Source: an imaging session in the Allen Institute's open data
# Visual cortex holds a still image while the mouse runs

Many sensory neurons announce a change and then fall quiet. In the primary visual cortex (V1) of this mouse, about a third of the neurons did something else. When a motionless pattern of stripes appeared, one group of them became active and stayed so for as long as the pattern remained, with no loss after 15 to 20 seconds. Each of four patterns had its own group, even when two patterns differed only in which stripes were black.

This lasting picture was strongest at the greatest depths imaged, near the border of layers 3 and 4. It weakened sharply when the mouse stopped running. It sometimes flipped into its own negative while the screen stayed the same, probably because the eye moved, and it left a faint negative trace that lasted more than ten seconds. Apart from a dip while the mouse paused to drink, it had little to do with whether the animal earned its reward.

## The circuit and the experiment

Signals from the retina pass through the thalamus and enter V1 mainly in layer 4 and the lower part of layer 3, then spread upward. Many V1 neurons prefer stripes of one orientation. Those called simple cells also need the light and dark stripes to fall in particular places, whereas complex cells accept the right orientation in any position.

The mouse was a three-month-old female whose neurons, excitatory and inhibitory alike, made the calcium indicator jGCaMP8s, concentrated in the cell body. A two-photon microscope followed 2,948 neurons for an hour, about 9.5 times a second. They lay in eight planes, each 0.4 mm wide, from 43 µm deep in layer 1 to 320 µm, probably the top of layer 4. Activity is given below as the percentage by which fluorescence exceeded a cell's baseline.

The animal was in the first stage of learning a change-detection task (Groblewski et al., 2020). A stationary grating filled the screen and every so often switched between vertical and horizontal (taking 0 degrees as vertical, by the usual convention), with no blank in between. A lick within a second earned water. There were 348 changes, 7 to 38 seconds apart. Each orientation came in two versions, which by the published design have black and white exchanged. I call these twins. The mouse was head-fixed on a disc and ran for 93% of the hour, at a median of 35 cm/s.

## Four gratings keep four groups of cells active

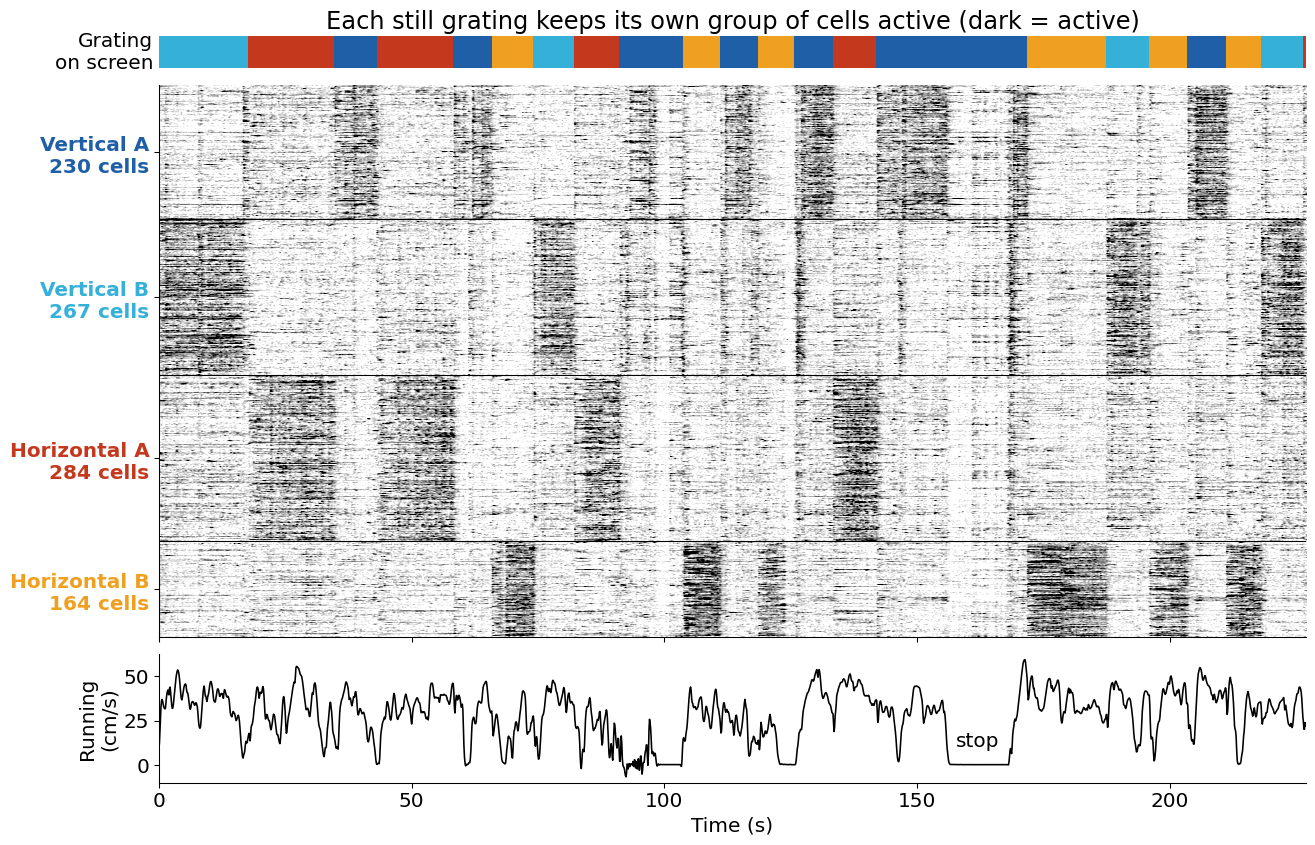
Each change set off a burst that reached half its height within about 50 to 70 ms. In all, 72% of neurons responded to at least one grating. The burst passed within a second, but the cortex did not return to a common resting state. Between 4 and 7 seconds after the change, 82% of neurons still distinguished the gratings to some degree. In 945 of them (32%), the grating on the screen explained more than a fifth of the trial-to-trial variation in this late activity, a level that shuffled trials did not reach. These "holding cells" are the rows of the figure, which shows nearly four minutes of the session.

Holding cells cared about stripe position as much as orientation. On trials not used to pick them, they averaged 24% above baseline for their own grating, 4% for its twin and 4% for the perpendicular gratings. Only 13% of them responded to the twin even half as well as to their favourite. Across the whole population, the activity patterns for two twins were 99% as far apart as the patterns for perpendicular gratings. The task has two categories, vertical and horizontal, but this cortex kept four separate states. From three seconds after a change onward, the most active group matched the screen 96% of the time.

In 45 long presentations during running, the active group stood at 27% after 4 to 7 seconds and 28% after 15 to 20. This was not lingering indicator, because the signal halved within about 0.4 seconds of the grating's removal. Nor did it come from the surrounding mesh of axons and dendrites, whose signal varied with the grating only a fifth as much.

The groups were intermingled. Holding cells within 30 µm of each other shared a favourite 27% of the time, against 26% by chance. Members of an active group also fluctuated largely independently, with average correlations of 0.04 to 0.06 from moment to moment and about 0.1 from trial to trial. The likeliest reading is that they are simple cells, each driven continuously by the stripes lying over its own patch of retina. They act as a group because the same picture suits them all.

## The held picture strengthens with depth and takes seconds to settle

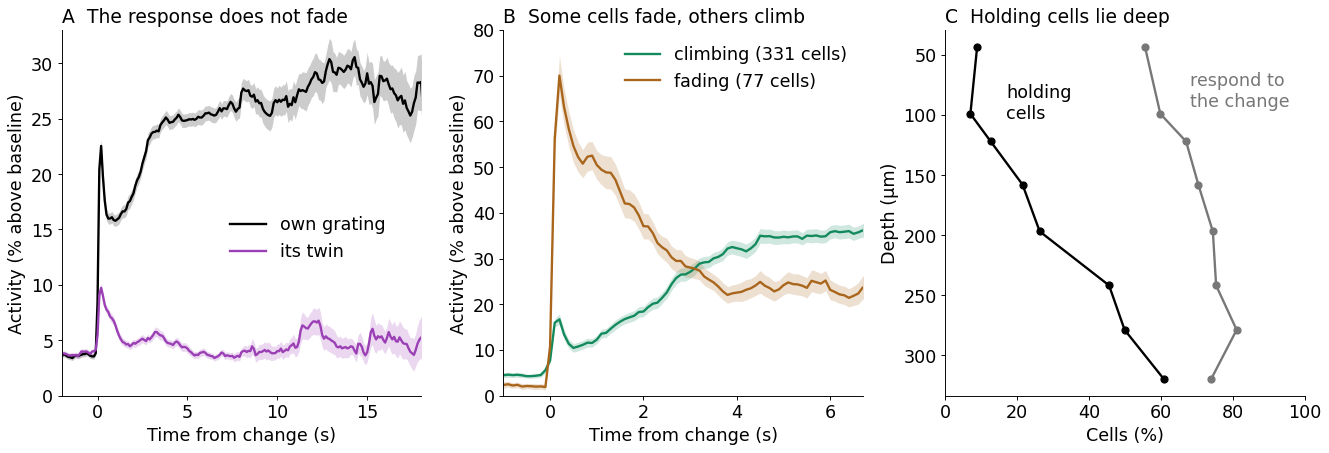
Holding cells made up 10% of neurons at 99 to 122 µm and 54% at 279 to 320 µm (panel C). Only 4 of the 45 layer 1 cells qualified. Responses to the change itself were spread much more evenly, at 64% of the shallow cells and 78% of the deep ones. Deep cells gave cleaner signals, but among cells of matched signal quality the holding fraction still rose from about 20% to 53%.

The picture was fainter near the surface, but it was not absent. Some 60% of the shallow cells distinguished the gratings late in a presentation, against 96% of the deep ones. Taken together, the shallow cells identified the grating on 98% of trials, just as the deep cells did. Upper layer 2/3 therefore also reported what was still there, through many weakly selective cells and fewer strong ones.

After the burst, the holding cells' average dipped and then rose to a plateau by about four seconds (panel A). That average conceals a handover between cells (panel B). About a third of holding cells climbed. On separate trials with uninterrupted running, they rose from 14% at one second to 35% after four. Their estimated firing rose too, though by less, about 1.6-fold. A sluggish indicator is an unlikely explanation, since their signal fell as quickly as that of other cells when the grating vanished. A smaller set began with a very large response and fell from 49% to 24% over the same period. Picking cells by their late activity favours climbers; among all neurons, 19% climbed and 13% faded.

As a result, the late pattern was not a weaker copy of the burst, although both identified the grating. The pattern that told twins apart in the burst correlated only 0.35 with the late one. The match rose to 0.53 at one second, 0.84 at two and 0.96 at three.

Other work has found that responsiveness increases from layer 2 down to layer 4 (O'Herron et al., 2020). Closeness to thalamic input is a plausible reason why deep cells hold best. Climbing and fading cells are also known in mouse V1, where parvalbumin interneurons drive the fading and some somatostatin interneurons drive the climbing (Heintz et al., 2022). A similar slow shift of inhibition could operate here, but the cell types were not identified.

## Stopping weakens the held picture

The mouse stood fully still, away from licks and changes, for only 43 seconds, spread over 16 presentations late in the session. In those moments the group matching the screen fell to 7%, compared with 24% during running in the same part of the hour. One such stop is marked in the first figure. The fall occurred in all six presentations that allowed running and stillness to be compared directly. For horizontal gratings, which are free of the flips described below, the drop was from 26% to 11%. Their picture was dimmed but not erased: the other groups fell to baseline, and the correct one still led 98% of the time. With vertical gratings it led only about 40% of the time.

Pauses to drink gave many more examples, although they add licking and reward to the slowing. Just under two seconds after a rewarded change, the mouse had slowed to 6 cm/s and the active group stood at 12%. After ignored changes, with the mouse running, it stood at 20%. The group recovered as running resumed.

Speed mattered little once the mouse was properly under way: activity stayed near 27% from 20 to more than 50 cm/s. The burst also survived stillness. At the 12 changes that found the mouse stationary, the population rose by 3.9 percentage points, against 4.0 during running, though from a lower starting level and to a lower peak.

Locomotion is known to shift V1 neurons from transient to sustained responses over fractions of a second (Horrocks et al., 2024). This session suggests that the same holds over many seconds. Running may raise the gain of the thalamus and cortex enough for weak, steady input to keep cells firing. It may instead jiggle the eye, so that the image is continually refreshed on the retina. These data cannot separate the two, or separate running from the arousal that accompanies it.

## Vertical stripes flip into their twin

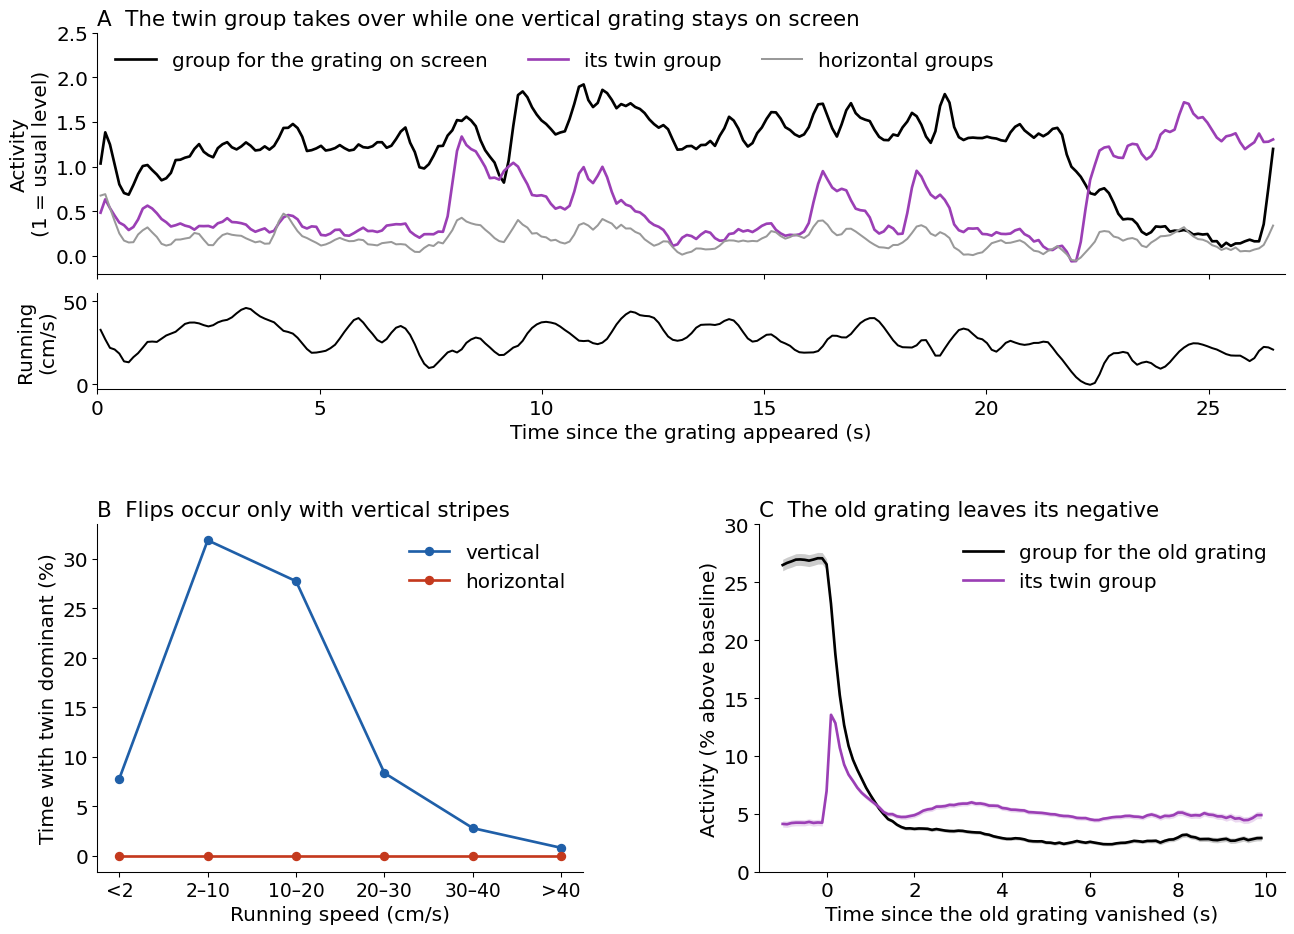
Sometimes the wrong group took over. With a vertical grating unchanged on the screen, the group for its twin would abruptly rise above the proper group, to more than half its usual driven level. Panel A shows a long example, beginning at 22 seconds. There were 83 such flips, in 59 of the 174 vertical presentations. They lasted a median of half a second and at most seven, and filled about 5% of the time after the response had settled. In the 174 horizontal presentations there were none.

Flips were most likely when the mouse slowed (panel B). They occupied 29% of vertical viewing time at speeds of 2 to 20 cm/s and about 1% above 40 cm/s. Horizontal gratings were seen for 152 seconds at those same slow speeds without a single flip.

A flip involved the whole depth of the imaged tissue. When the upper planes flipped, twin cells in the two deepest planes rose to 80% of the level their own grating would evoke, from 7% at other times. The horizontal groups barely moved. General arousal or movement of the brain should not single out one of four intermingled groups in this way.

The probable cause is eye movement. Head-fixed mice make rapid gaze shifts that are mainly horizontal and average about 12 degrees (Meyer et al., 2020). A sideways shift of one stripe width turns a vertical grating into its twin on the retina, but merely slides a horizontal grating along itself. No eye record was available, so this remains an inference. If it is right, the holding cells report the image on the retina, uncorrected for gaze, and this mouse kept a remarkably consistent gaze whenever it ran fast. What looks like a spontaneous switch of cortical state would be an accurate response to a moved eye.

## The old grating leaves its negative behind

When a grating vanished, the group for its twin fired, although that twin had not been shown (panel C). These cells jumped from 4% to 13%, a rise nearly half as large as that of the group for the incoming grating. More than half of this may be a general response to any change, since the remaining group also rose, by 5 points. But the previous picture mattered widely. In 41% of all neurons, against about 1% expected by chance, the burst to a given grating depended on which twin had preceded it.

A quieter imbalance followed. Three to five seconds into the new grating, a group stood at 3.0% if its own grating had just been shown, and at 5.6% if the twin had. The difference had this sign in 78% of holding cells, and it was still present, at half the size, at 10 to 15 seconds. Six seconds after a change, the population revealed which of the two possible gratings had come before on 73% of trials.

The two effects had different time scales. The lasting imbalance doubled with longer exposure, from 1.7 points after gratings shown for under 8 seconds to 3.5 points after those shown for over 12. The burst did not grow over that range.

Both fit a circuit that compares each part of the image with its recent past. Where a black stripe disappears, the retina sees brightening, just as if a white stripe had arrived. That would explain the burst. The slow part resembles a negative afterimage, and in primates colour afterimages have been traced largely to adaptation in the retina (Zaidi et al., 2012). Fatigue of the recently active cortical cells could also contribute. Either way, the pathway was adapting even while its average response held steady.

## Preferences mostly last the hour

Of the cells that were clearly selective in the first 20 minutes, 80% had the same favourite grating in the last 20. The figure was 93% between interleaved trials within the early period, so some real change occurred beyond measurement noise. The population code tolerated it: patterns from the first 20 minutes identified 94% of the gratings in the last 20.

The strength of the held response fell by about a third, from 31% to 21%. The focal planes moved by no more than 1.5 µm, which makes loss of focus an unlikely cause. The fall was nearly as large at matched running speeds, and it affected horizontal gratings at least as much as vertical ones, which argues against a sideways drift of gaze. Overall fluorescence dimmed by 9%, so part of the loss may be optical. My guess is that falling arousal also contributed. One session gives no grounds for calling it learning.

## The cortex and the legs register changes that the tongue ignores

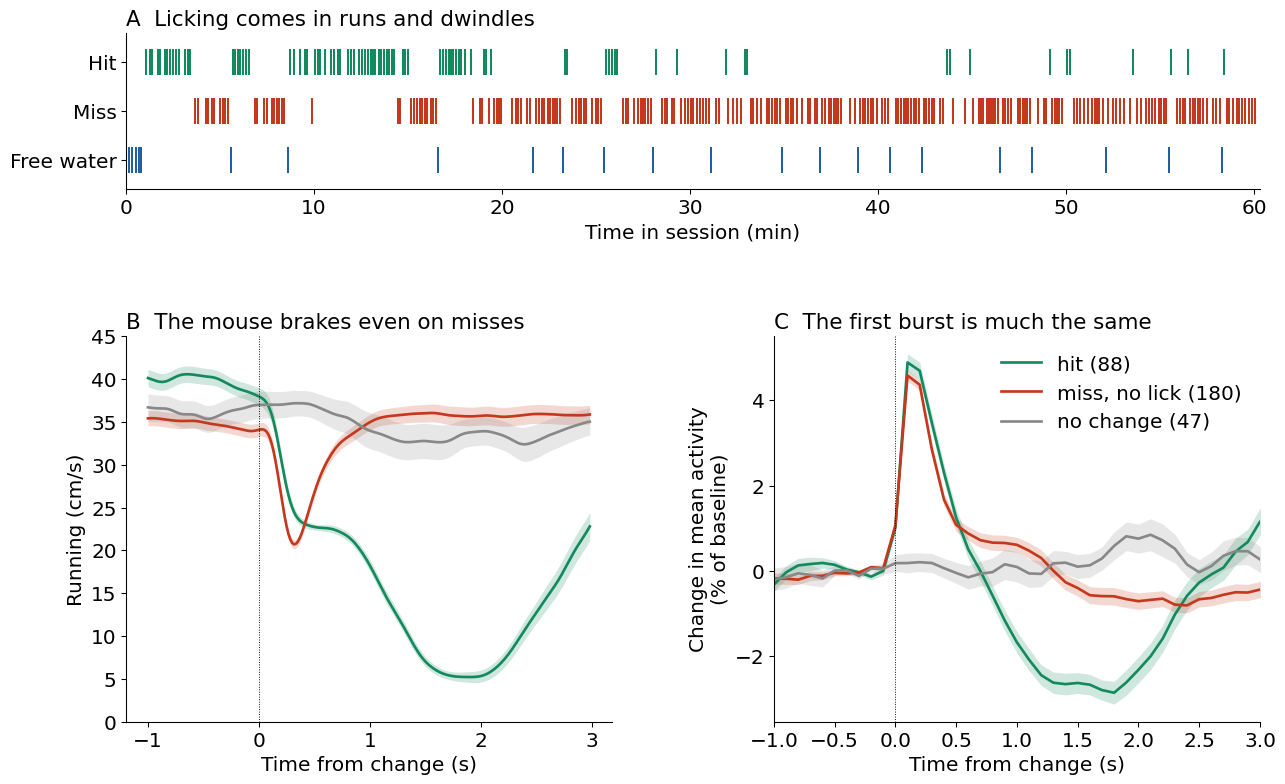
The mouse licked in time for 90 of 325 changes, and for only 1 of 52 sham changes. On another 35 changes it licked outside the allowed window, nearly always too late. Its hit rate fell from 65% in the first 20 minutes to 9% in the last. Hits came in runs (panel A): a hit followed a hit 76% of the time and followed a miss 6% of the time. A free drop of water, given after ten misses in a row, often restarted the behaviour. The next change was a hit in 8 of 18 cases, compared with 4 of 102 during long runs of misses.

Yet the mouse reacted to most of the changes it missed. On 180 misses during running, with no lick at all, its speed dropped from 34 cm/s to a minimum of 21 at 0.3 seconds and recovered within about a second (panel B). It slowed by more than a fifth on 81% of these misses, 91% of hits and 13% of sham changes. The braking came well before the typical lick, at 0.78 seconds, and persisted to the end of the hour.

V1 also responded much the same way on hits and misses (panel C). The burst averaged 4.3 points on hits and 3.9 on misses, and the gap vanished once running speed and time in the session were allowed for. The burst identified the new grating on 99% of hits and 94% of misses. The two outcomes diverged only later, as the mouse slowed to drink. By 4 to 7 seconds the held response again differed by less than one point between hits and misses from the same part of the hour. Activity before a change did predict a hit, but not reliably beyond what recent reward, licking and running already predicted.

Most misses were therefore not failures to register the change. The limiting step seems to lie beyond V1, in whether the animal was disposed to lick. Sudden light is known to arrest running through a pathway from visual cortex to the superior colliculus (Liang et al., 2015). The braking could be a mild form of that reflex, or a learned preparation to drink that outlasted the licking.

## What this session adds

In this one mouse, V1 carried two signals about a still scene. A brief, widespread burst marked the difference between the new image and the old. A slower signal, strongest in the deeper cells and during running, described the stripes currently in view. The animal's nearly constant running and the long, uninterrupted gratings of early training probably made the second signal so easy to see. Recording the eye alongside these cells would test both the explanation of the flips and whether running sustains the picture through cortical gain or through retinal motion.

